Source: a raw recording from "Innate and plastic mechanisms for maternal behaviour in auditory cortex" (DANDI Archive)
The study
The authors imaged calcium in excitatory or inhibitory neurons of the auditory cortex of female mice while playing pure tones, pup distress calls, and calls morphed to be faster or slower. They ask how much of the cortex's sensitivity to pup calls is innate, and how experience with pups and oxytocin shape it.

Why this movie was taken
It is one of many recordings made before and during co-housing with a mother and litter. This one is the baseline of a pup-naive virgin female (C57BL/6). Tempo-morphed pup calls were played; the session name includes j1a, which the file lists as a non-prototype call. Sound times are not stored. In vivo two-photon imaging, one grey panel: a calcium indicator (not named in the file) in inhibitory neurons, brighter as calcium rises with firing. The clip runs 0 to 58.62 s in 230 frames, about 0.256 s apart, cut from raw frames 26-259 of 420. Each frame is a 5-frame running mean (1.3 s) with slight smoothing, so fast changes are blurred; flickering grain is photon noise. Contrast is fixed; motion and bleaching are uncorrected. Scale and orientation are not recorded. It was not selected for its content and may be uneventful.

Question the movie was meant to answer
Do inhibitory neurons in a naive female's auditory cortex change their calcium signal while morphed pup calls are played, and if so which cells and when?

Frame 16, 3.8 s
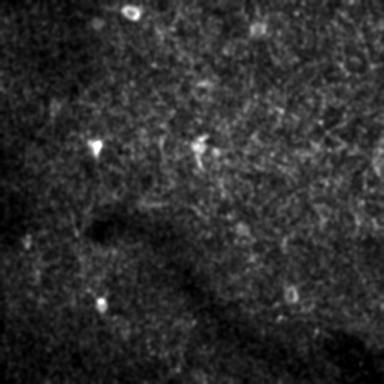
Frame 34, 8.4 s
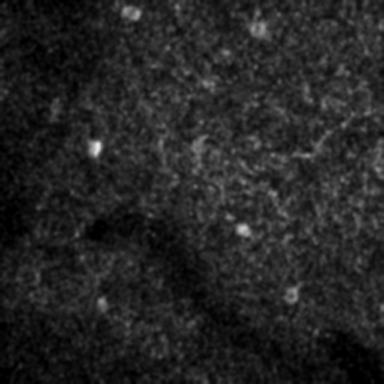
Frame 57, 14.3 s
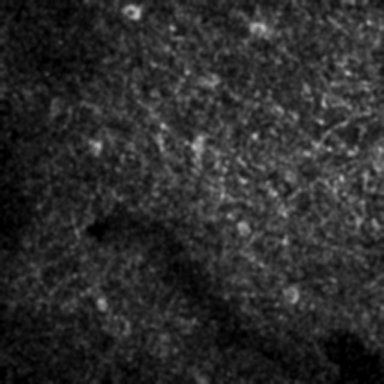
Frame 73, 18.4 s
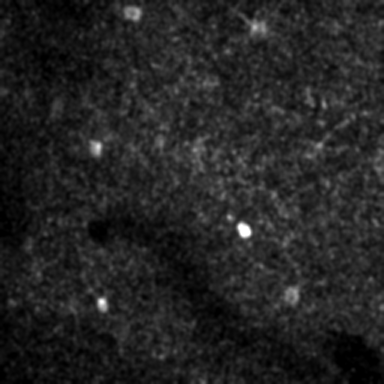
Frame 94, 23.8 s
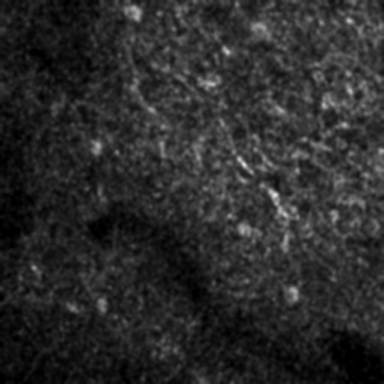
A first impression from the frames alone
Much the same group of interneurons is visible together at 1.5 s and again near 52-55 s, with part of it near 45 s. Seen: at 1.5 s the left-hand, below-band and lower left-edge somata are bright, the star-shaped cell shows with a process, and faint signal lies at the later sites of the cell above the band and the lower-edge cell. The same cells are conspicuous together at 51.7-55 s, and several are at 45.1 s. Most are absent or weak near 25-35 s. Inference: an inhibitory ensemble may share input or be engaged by a particular call or state. It appears about 1-3 s before neuropil rises near 3.6 and 54.5 s, so it could precede them. Returning to a similar depth would also bring back the same faint cells, although the neighbouring rings change little.

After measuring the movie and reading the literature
A few inhibitory cells brighten together, cause unknown
In one mouse's auditory cortex, six selected inhibitory nerve cells tended to brighten together over one minute, four or more at once at five of seven moments; this is probably real shared activity of an already known kind, but what drives it could not be tested.

What drives these cells cannot be told from this clip: sound times, pupil, running, cell types and a z-stack are all missing. The one proxy I could test, image movement, came out against a movement trigger. Only 1 of 7 ensemble peaks has raised movement in the 3 s before it, and the lag correlation stays within its shuffle.

What is seen is co-activity. Four or more of the six named cells are on at 5 of 7 peaks (1.3, 4.4, 48.4, 52.7, 55.0 s), and all six at only one (55.0 s). At 20.7 and 45.3 s just two and three join. Frames with at least four on number 45 (null 95% 27). Mean pairwise r is 0.67, and choosing the best six of fifteen does not explain it (0.70 against 0.41). So "much the same group" is too strong: at 1.3 s the lower-edge cell is absent and the left soma weak, and before the movement only 7 of 15 pairs pass. It is a loose subset, and a seventh soma joins at 6 of 7 peaks.

Focal depth is the serious rival. In the 41-42.5 s movement, ring R1 loses its shape (0.83) and dims by 6 MAD; at events it keeps shape (0.97-0.98) and brightness. Texture at 1.3 s is not closer to that at 52-54 s (0.56) than to quiet frames (0.64-0.66), so the plane did not simply return. Against my reading, ring R3 changes shape at both 1.3 and 52.7 s (0.92 against 0.937), vessel and texture matches fall as the group rises, and regressing several texture components halves the correlation. Some axial contribution remains possible.

The running mean and fixed contrast could not make distant cells agree, since the shuffles keep the same smoothing, but they blur order and clip two cells. The unseen raw frames could change how typical this is.

Neuropil swells about every 10 s; the ensemble does not follow that rhythm or lead the swells. Whether the rhythm marks the sounds is inferred, and one call type could still be responsible.

Co-active sextets also pass shuffles in 5 of 5 other movies, including after removing texture match, although they track it at up to r 0.72. These particular cells could not be followed.

The nearest known work I opened, PMC9279161, shows that V1 interneurons of one type correlate spontaneously and follow brain state; PMC6557841 gives similar correlations. What remains new is one uncontrolled example in naive auditory cortex. The source record does not mention it; the paper could not be opened.

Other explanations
1. Return to a similar focal depth, about 20%.
For: the R3, vessel and texture changes above; texture partial r with the ensemble -0.66, and with the movement axis +0.63, though that axis reads only 0.10-0.11 at events against 0.77 in the movement.
Against: texture at 1.3 s is less like 52-54 s (0.56) than like quiet 10-13.5 s (0.64-0.66); R1 keeps shape and brightness. A small axial contribution is not excluded.

2. A particular call engages the group, about 20%. Not excluded, since sound times are absent. Neuropil swells about every 10 s (gaps 10.5, 9.7, 10.5, 11.0 s; 59% of variance at 10.24 s) and the ensemble has 2% at that period. That the swells mark the sounds is my inference. One call type among several need not recur regularly.

3. Movement-triggered recruitment, about 15%. One displacement, 1 of 7 peaks within 3 s, lag test not significant.

4. Chance from slow traces, about 5%. Against: selection-corrected shuffle and coincidence counts. For: only about seven peaks, and quiet-period r 0.18.

5. Ensemble leads neuropil by 1-3 s: not supported. Lagged r is -0.14 to -0.02 from -5 to +5 s.

6. Neuropil bleed-through, under 5%: local background subtracted, r -0.10, and neuropil regression leaves 0.73 for the best sextet.

7. Data handling, under 5%. The 5-frame running mean widens transients and hides order but acts on each pixel, and shifted traces keep the same smoothing. It cannot create co-activity between distant cells, though it could merge events up to 1.3 s apart. Fixed contrast clips two cells. The excerpt could make a chance run look typical: raw frames 0-25 and 260-419 were not seen.

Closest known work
Nearest: PMC9279161 (opened by passages): two-photon imaging of identified interneurons in mouse V1. Spontaneous correlations are stronger within a subclass, type or subtype than across, and state modulation follows one transcriptomic axis. Same: a subset of interneurons co-fluctuates. Differs: V1, known types, running and pupil recorded. Left as new: only that a similar loose co-activity is visible in one naive auditory-cortex field; no new principle.

PMC6557841 (opened by passages): in awake V1, PV and VIP cells are highly synchronised (PV median r 0.53) and SST cells split into an uncoupled and a strongly coupled group. Same: size of correlation. Differs: area, types known, spontaneous activity analysed.

PMC10216262 (opened by passages): auditory cortex SOM and non-SOM cells are individually raised or lowered at arousal transitions. Same area; pupil measured; no such ensemble in the passages read.

PMC8058405 (opened by passages): running strongly modulates auditory cortex firing. Electrophysiology, not interneuron ensembles.

PMC7318612 (opened by passages): z shifts of several microns create false signals mainly in synapses.

PMC6968873 (abstract only): stable spontaneous correlation networks in auditory cortex.

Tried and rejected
Automatic cell detection in main, first version, was dominated by neuropil spots and not used; replaced by hand-picked somata. My own idea that movement or arousal recruits the group was tested with image speed and failed: 1 of 7 peaks within 3 s of raised movement, lag correlation within its null. The neuropil-lead test found nothing. R2, M and C shape indices vary with the cells' own activity and with neuropil; M has r -0.31 with the ensemble, so they were not taken as clean depth measures. R3 is mixed and is reported as evidence against. Onset order at 50-54 s (half-rise 50.7-52.2 s) was not interpreted because of the 1.3 s running mean.

